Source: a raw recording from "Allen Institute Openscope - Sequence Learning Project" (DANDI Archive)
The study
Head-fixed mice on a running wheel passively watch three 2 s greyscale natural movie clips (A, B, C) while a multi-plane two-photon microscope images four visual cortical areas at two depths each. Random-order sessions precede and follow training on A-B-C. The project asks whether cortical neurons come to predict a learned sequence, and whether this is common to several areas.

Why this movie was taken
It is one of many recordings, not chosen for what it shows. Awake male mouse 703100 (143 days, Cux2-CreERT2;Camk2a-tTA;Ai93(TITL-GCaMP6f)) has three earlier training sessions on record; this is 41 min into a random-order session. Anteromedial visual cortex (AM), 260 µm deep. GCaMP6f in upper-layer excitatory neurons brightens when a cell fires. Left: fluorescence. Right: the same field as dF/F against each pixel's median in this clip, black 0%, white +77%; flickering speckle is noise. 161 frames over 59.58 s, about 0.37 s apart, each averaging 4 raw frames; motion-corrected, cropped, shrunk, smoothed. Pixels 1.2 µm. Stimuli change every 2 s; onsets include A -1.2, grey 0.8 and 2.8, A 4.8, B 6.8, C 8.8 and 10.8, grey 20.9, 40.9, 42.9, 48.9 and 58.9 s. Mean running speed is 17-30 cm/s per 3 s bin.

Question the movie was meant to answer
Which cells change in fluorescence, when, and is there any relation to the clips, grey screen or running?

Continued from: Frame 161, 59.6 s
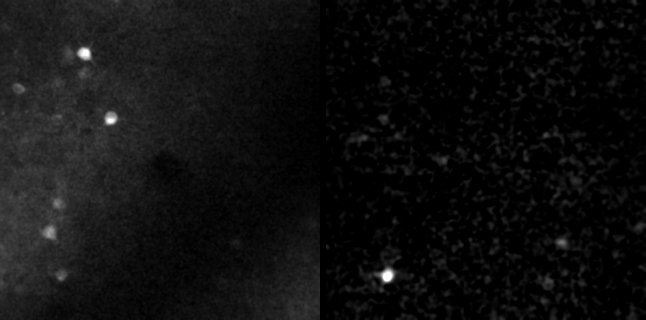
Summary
In this patch of AM, sparse excitatory neurons integrate visual, recurrent and feedback input. Spikes admit calcium, which GCaMP6f reports as brightening that fades over several hundred milliseconds. Throughout the minute, activity moved between small sets of cells while most stayed quiet, usually with about two clearly active at once. Several joined within the first second of B (7.4-7.8 s), another group rose 0.6 s into the next B (13.4 s), and a new cell fired abruptly in C at 9.7 s. The broadest co-activation came at 33.1 s, early in A. Firing also moved between cells in uniform grey (41-45 s). Some neurons fired in separate episodes (21.2, 23.8, 25.3 and 27.6 s), two flanking a bright soma tended to fire together, and one cell outlasted two stimulus changes (44.7-47.7 s). Calcium filled probable dendrites at 32.0 and 43.2 s, and most extensively in two intense bursts, at 52.5 and 53.2-53.6 s. Near silence recurred at 19.7, 30.5-31.7 and 48.0 s. A scattered group rose at 59.2 s, leaving one strong cell at 59.6 s.

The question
The movie answers this partly. The number of active cells hardly differs between A, B, C and grey, but which cells are active does relate to the clip: non-adjacent showings of the same stimulus evoke more similar activity than shuffled orders predict (p about 0.001). A handful of cells carry this. One fired 0.4-1.0 s into four of eight B clips and clearly in nothing else, one early in several A clips, and two at 1.1-1.5 s into three of seven C clips. All skipped many showings, as expected if responses to movies are episodic and variable in gain, as in V1 [PMC8397750]. Many other bursts, including those in grey, had no fixed stimulus relation. The field-wide signal was higher in the first 1.2 s of a clip than later in 20 of 23 showings, so visually driven neuropil probably contributes. The mouse never stopped, so rest cannot be compared. More cells tended to be active when running was slower (rank correlation -0.59 over 20 bins), the direction reported for AM [PMC8967903], but stimuli changed too, so this is only suggestive. Prediction is not testable here.

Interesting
1. The two brightest somata stay bright with little dF/F change, and look filled where several active cells show dark nuclei. They may overexpress the indicator, have nuclear GCaMP or hold high resting calcium. Their steadiness is clear; the cause is not, since display saturation could hide a nucleus. Nuclear co-labelling, lifetime calcium imaging or targeted recording could test this.

2. One neuron restarts several times at 21.2-27.6 s, in grey, B and C, without a fixed place in the stimulus cycle. This could reflect intrinsic bursting, recurrent input or clip features. The episodes are clear, the mechanism unknown. More repeats of each clip, long grey periods and patch recording with synaptic blockers could separate these.

3. Process signals vary: a small spot outlasts its process at 32.0-32.8 s, whereas in the bursts at 52.5 and 53.6 s the processes clear within about a frame while the soma decays over a second or more. Local dendritic events may differ from backpropagating spikes. I am fairly confident of dendrites in the two bursts, less so of the spot. Fast volumetric imaging of sparsely labelled cells, with a structural marker for focus, would test it.

